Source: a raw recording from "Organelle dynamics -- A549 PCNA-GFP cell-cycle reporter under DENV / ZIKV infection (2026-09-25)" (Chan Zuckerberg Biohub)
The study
Live A549 human lung adenocarcinoma cells, endogenously tagged with PCNA-GFP, were left uninfected or infected with dengue or Zika virus at MOI 5 (70,000 cells seeded per well) and filmed in 3D on a correlative label-free and light-sheet microscope. The collection pairs a cell-cycle reporter with label-free phase to follow cells through infection: 33 fields per condition, one well each.

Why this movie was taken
It is one of the Zika fields (well C4), not chosen for what it shows, so it may be uneventful. Left: PCNA fluorescence in white, which marks DNA replication foci in S phase. Right: phase of the same field, one plane. No channel reports which cells are infected. 91 frames, 30 min apart, from 3 to 48 h after infection; virus was added before filming. 0.227 µm per pixel. Fluorescence is a projection that may not span the full cell depth, at gamma 0.55 with fixed contrast; bright parts can saturate. Bleaching, drift and focus are uncorrected. Fields of one well may overlap, so they are not independent replicates.

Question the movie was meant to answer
How, if at all, do PCNA pattern and brightness, cell division, cell shape and cell survival change over time in a culture exposed to Zika virus?

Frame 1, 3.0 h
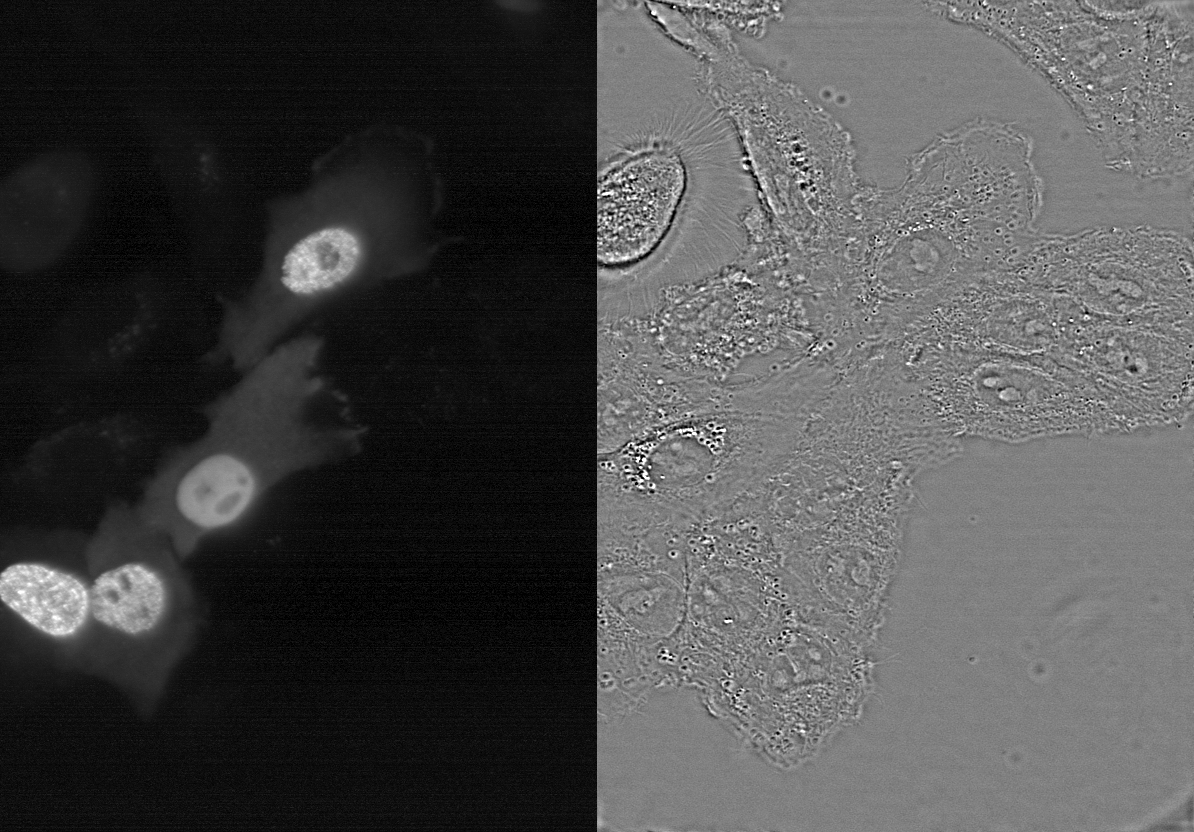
These are A549 lung adenocarcinoma cells, flat epithelial cells growing as a loose island with free, ruffled margins. PCNA is the sliding clamp that holds DNA polymerases on the template. In G1 and G2 it is spread through the nucleoplasm, and in S phase it gathers at replication sites, so its pattern reports cell-cycle stage. Zika virus replicates its RNA on remodelled ER membranes in the cytoplasm, and the experiment asks whether exposure alters replication, division, shape or survival.

At 3 h the culture is spread and cycling. Three nuclei are in S phase, their PCNA packed into many fine foci throughout the nucleoplasm, which suggests early to mid S. A fourth has smooth PCNA excluded from its nucleoli, so it is in G1 or G2; one frame cannot separate these. Many neighbours with clear nuclei and nucleoli in phase show almost no PCNA-GFP, probably because they are untagged or express little; their cycle stage is unreadable here.

One cell has rounded up on radiating retraction fibres, probably for mitosis, although early detachment or death is possible. One cell carries a ring of perinuclear vesicles. Such early vesicles cannot be assigned to Zika, and nothing identifies which cells are infected.

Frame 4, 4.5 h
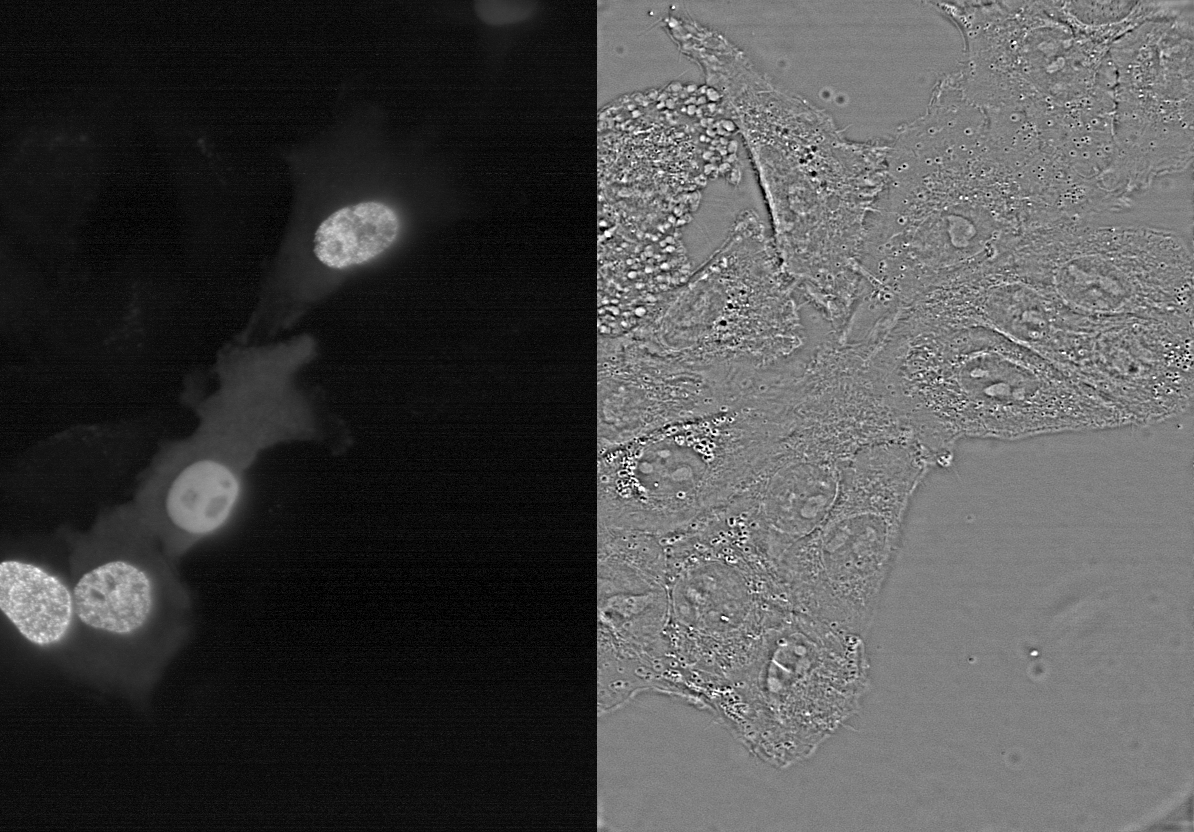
The rounded cell was probably in mitosis and has now left it. By 3.5 h two blebbing bodies lay at the field edge where the single rounded cell had been, and by 4.0 h a mass of bubble-like blebs covered a much broader area than that cell, remaining spread at 4.5 h. Its faint, cell-wide PCNA signal faded as the cell flattened. Cortical blebbing during cytokinesis and respreading would explain this order, whereas an apoptotic cell should shrink and compact. The field edge cuts the cells off and nuclei are hard to see beneath the blebs, so early death is not fully excluded. Death this early would in any case precede the usual Zika cytopathic effects.

The other PCNA-positive cells continue as before: three nuclei keep fine replication foci, and the smooth nucleus stays smooth, so none visibly changes stage. The uppermost S-phase cell migrates while replicating; it pulls its rear away from its neighbour, and its leading lamella closes the gap to the next group.

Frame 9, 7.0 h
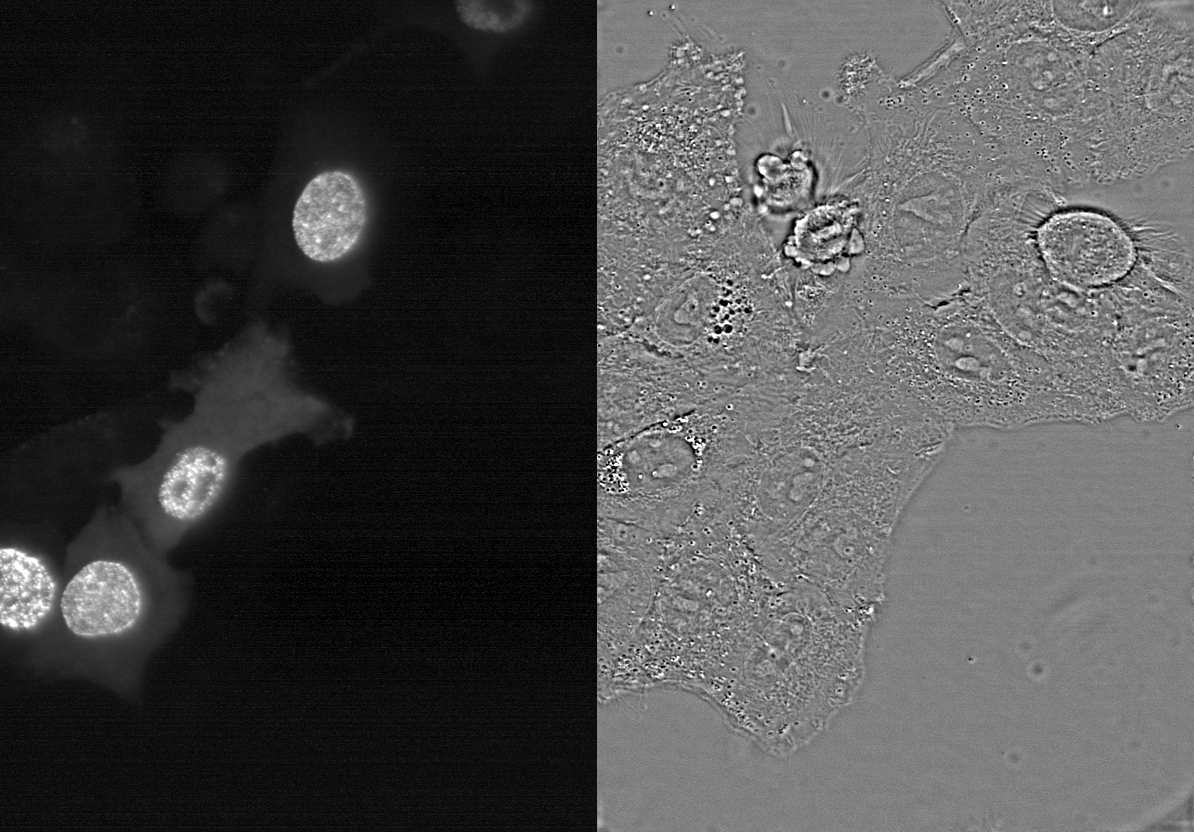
The cell that held smooth PCNA has loaded its clamps onto DNA: the pattern stayed even through 6.5 h, then broke into bright foci by 7.0 h. This probably marks G1-to-S entry, so the cell was more likely in G1 than G2. The foci look coarse for newly begun S, so a damage response remains possible. A nucleus at the field edge gained texture from about 6 h, probably also starting replication. The leftmost S-phase nucleus now has larger, brighter foci, consistent with mid to late S.

Weakly tagged cells are also dividing. One rounded at 5.0 h and had flattened by 5.5 h, probably into two daughters; another is now rounded on retraction fibres. A spread cell became two blebbing bodies within 30 min, resembling cytokinesis, although apoptosis would look similar.

The bubble-covered mass has flattened into spread cytoplasm with a visible nucleus, which supports blebbing mitotic exit over death. Nothing here yet points to a viral effect.

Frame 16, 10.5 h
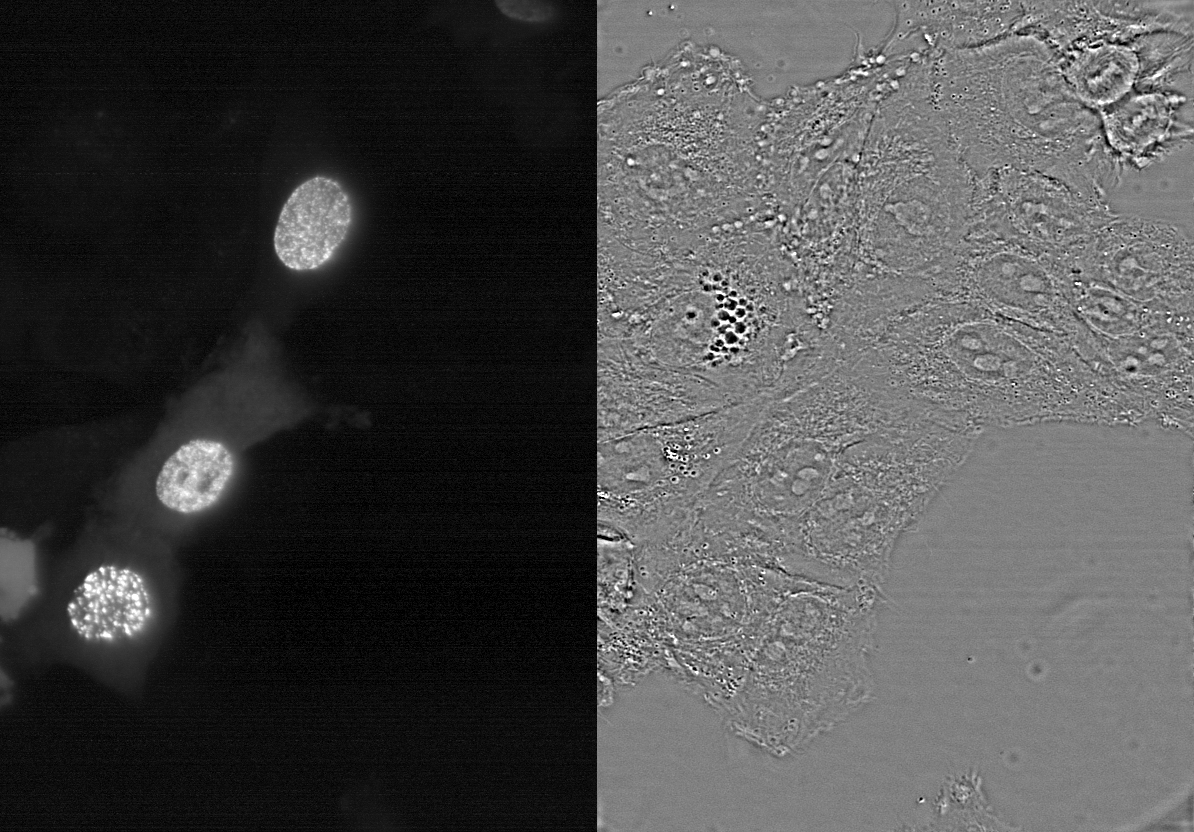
The leftmost tagged cell has finished replicating and is probably entering mitosis. Its PCNA gathered into large late-S foci by 8.0 h, was smooth by 9.0 h as clamps came off DNA in G2, then by 10.0 h filled an angular, cell-wide area, as nuclear envelope breakdown would cause. G2 thus seems brief, though the field edge cuts this cell off, and nuclear leakage would look similar.

Its neighbour has gone from fine foci to sparse, coarse ones, consistent with progress from mid to late S. The cell that loaded clamps near 7.0 h now carries finer, more even foci in a larger nucleus, which supports early S over damage. The uppermost nucleus keeps fine foci.

The two blebbing bodies flattened into spread cytoplasm within an hour, so cytokinesis fits and apoptosis does not. The rounded cell had also respread by 7.5 h. A new touching pair, probably daughters, appeared at 10.5 h. Cycling and survival thus continue, with no evident viral block.

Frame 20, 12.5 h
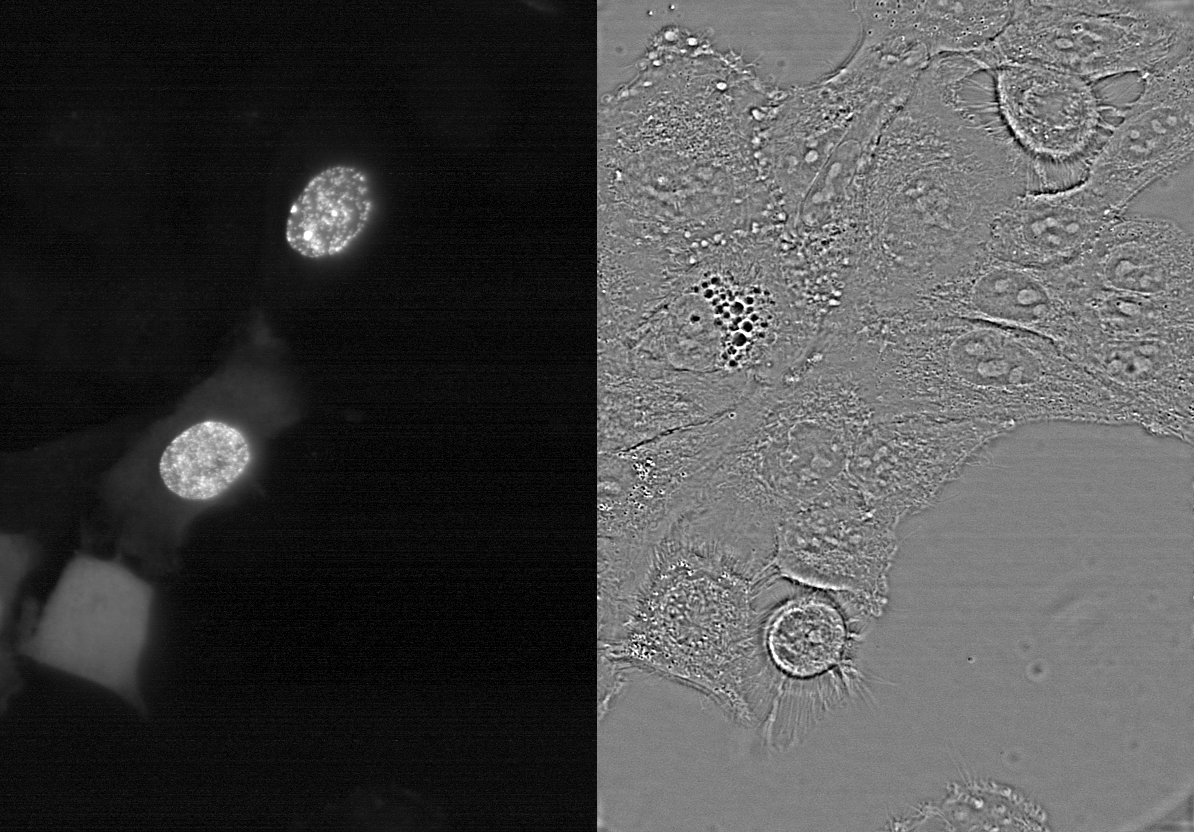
The tagged cell next to the field edge has finished S phase, crossed G2 and probably entered mitosis. Its coarse late-S foci were mostly gone by 11.0 h as clamps unloaded. PCNA was smooth and excluded from nucleoli at 11.5 and 12.0 h, then filled the whole angular cell by 12.5 h. No nucleus is clear there in phase and retraction fibres surround the cell, so nuclear envelope breakdown fits, although it has not fully rounded and rupture remains possible.

Its edge neighbour contracted at about 10.5 h and was flat again by 11.0 h, which fits a mitosis of ordinary length. Its cytoplasm still holds PCNA, as it would if released protein had not yet returned to the nuclei, but the edge hides any daughters and persistent leakage remains possible.

The uppermost nucleus now has larger foci, some at its rim, marking mid-to-late S. The middle one enlarges with fine foci.

Weakly tagged cells still divide: the touching pair respread by 11.0 h, a marginal cell contracted at 11.5 h and probably split by 12.0 h, and two more are rounding. Replication and division show no general block.

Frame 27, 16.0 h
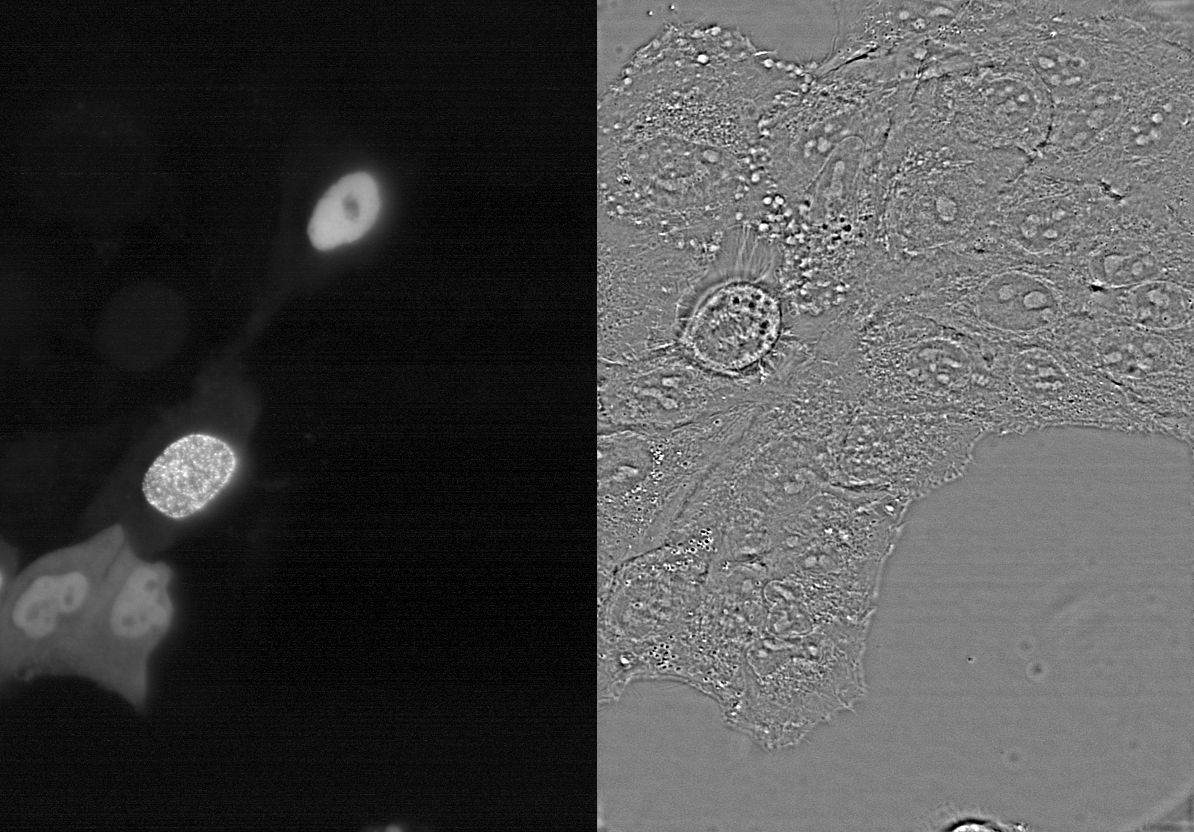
The tagged cell near the field edge completed mitosis, which rules out the rupture I had left open. It contracted and blebbed by 13.0 h, then respread by 13.5 h around two nuclei that re-imported PCNA. Both are smooth with clear nucleoli, as expected of early G1, although the membrane between them is too faint to prove cytokinesis. PCNA also remains high in their cytoplasm, so the edge neighbour's cell-wide signal after its contraction is probably post-mitotic too.

The uppermost cell finished replicating: sparse, coarse late-S foci at 14.0 h were gone by 15.0 h, leaving smooth PCNA around a nucleolus, which marks G2. The middle nucleus still replicates with fine foci about 9 h after loading clamps, so its S phase is not yet late.

A second vesicle-laden cell, whose perinuclear vesicles swelled from about 6 h, rounded up at 16.0 h with faint PCNA throughout, probably entering mitosis with its vesicles. The lower rounded cell became two bodies at 13.0 h and respread, and a long cell at the sheet margin contracted at 14.5 h and probably split at 15.0 h. I see no clear death or general block to division.

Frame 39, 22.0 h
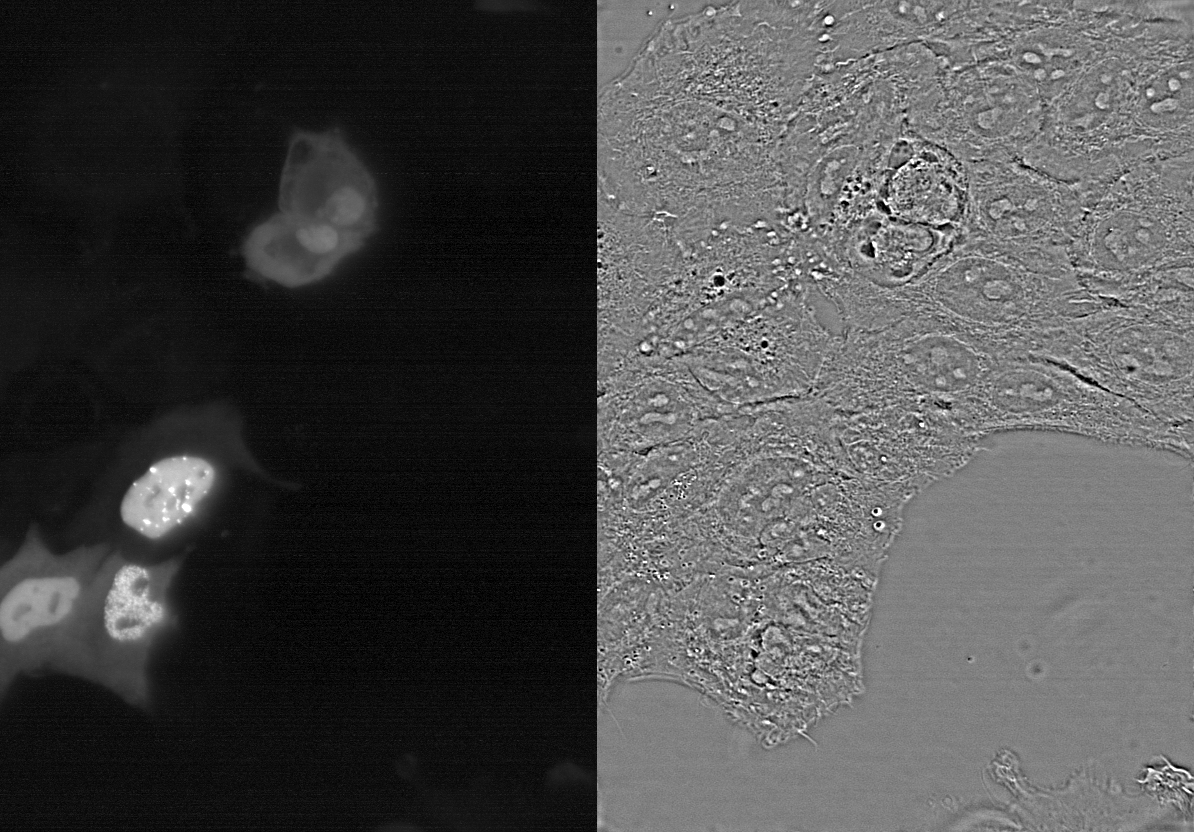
The uppermost tagged cell has divided, confirming that it was in G2. By 17.0 h it had retracted and PCNA filled its cytoplasm, as nuclear envelope breakdown would cause; at 18.0 h it was round with a metaphase plate, and by 19.0 h it was two unequal bodies. The daughters respread and by about 20 h each re-imported PCNA into a small nucleus, pressed to one side of a larger PCNA-poor region that is granular in phase. Granular texture suggests crowded organelle membranes rather than fluid. Zika gathers its ER-derived replication vesicles beside the nucleus in A549 cells (PMC13288479), but an ordinary organelle cluster could look similar. Small clear pockets had also opened at their margins by 22.0 h, possibly vacuoles.

The middle nucleus is finishing replication: its foci coarsened from 18.0 h, and only a few bright late-S sites remain over smooth PCNA. Its S phase has lasted about 15 h, which is long, but one cell without a control cannot implicate infection.

Below it, one post-mitotic nucleus loaded clamps by 20.0 h, probably entering S after a G1 of about 6.5 h, while its neighbour stays smooth. That asynchrony and a visible boundary favour separate daughter cells. The vesicle-laden cell also divided: by 16.5 h two nuclei lay side by side, each daughter with a share of the vesicles.

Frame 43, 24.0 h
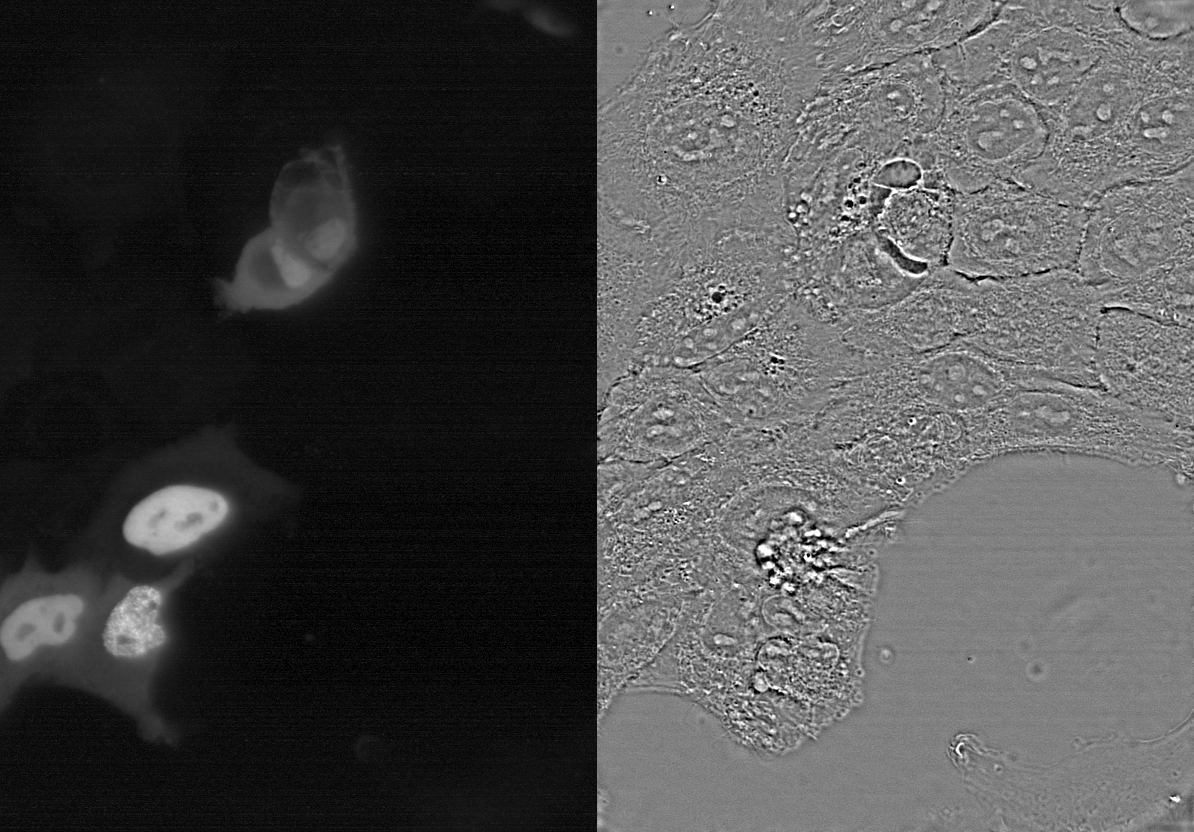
The middle tagged cell has finished replicating and entered G2. Its late-S PCNA foci were almost all gone by 22.5 h, and the signal then stayed smooth around the nucleoli through 24.0 h, so clamps unloaded within about half an hour. S phase therefore took about 15.5 h, slow but complete. Below it, one sister keeps many replication foci and the other stays smooth, still probably in G1.

The uppermost daughters have not recovered their shape. Clear, smooth-walled spaces enlarge and change form around the granular, PCNA-poor body of the upper daughter, while the lower daughter's nucleus is squeezed into a wedge by its own PCNA-poor region. The clear spaces favour vacuoles over merely slow spreading, but cell-in-cell engulfment or fluid trapped between the cells could look similar. Their nuclei retain PCNA, so death is not evident.

A weakly tagged cell in the sheet below them lost its nuclear outline at 23.0 h, furrowed at 23.5 h and was two flat cells by 24.0 h, a prompt division. Another, beside the G2 cell, contracted into a blebbing mass between 23.5 and 24.0 h. Earlier blebbing cells here respread, so mitotic exit is as plausible as apoptosis until its fate is seen.

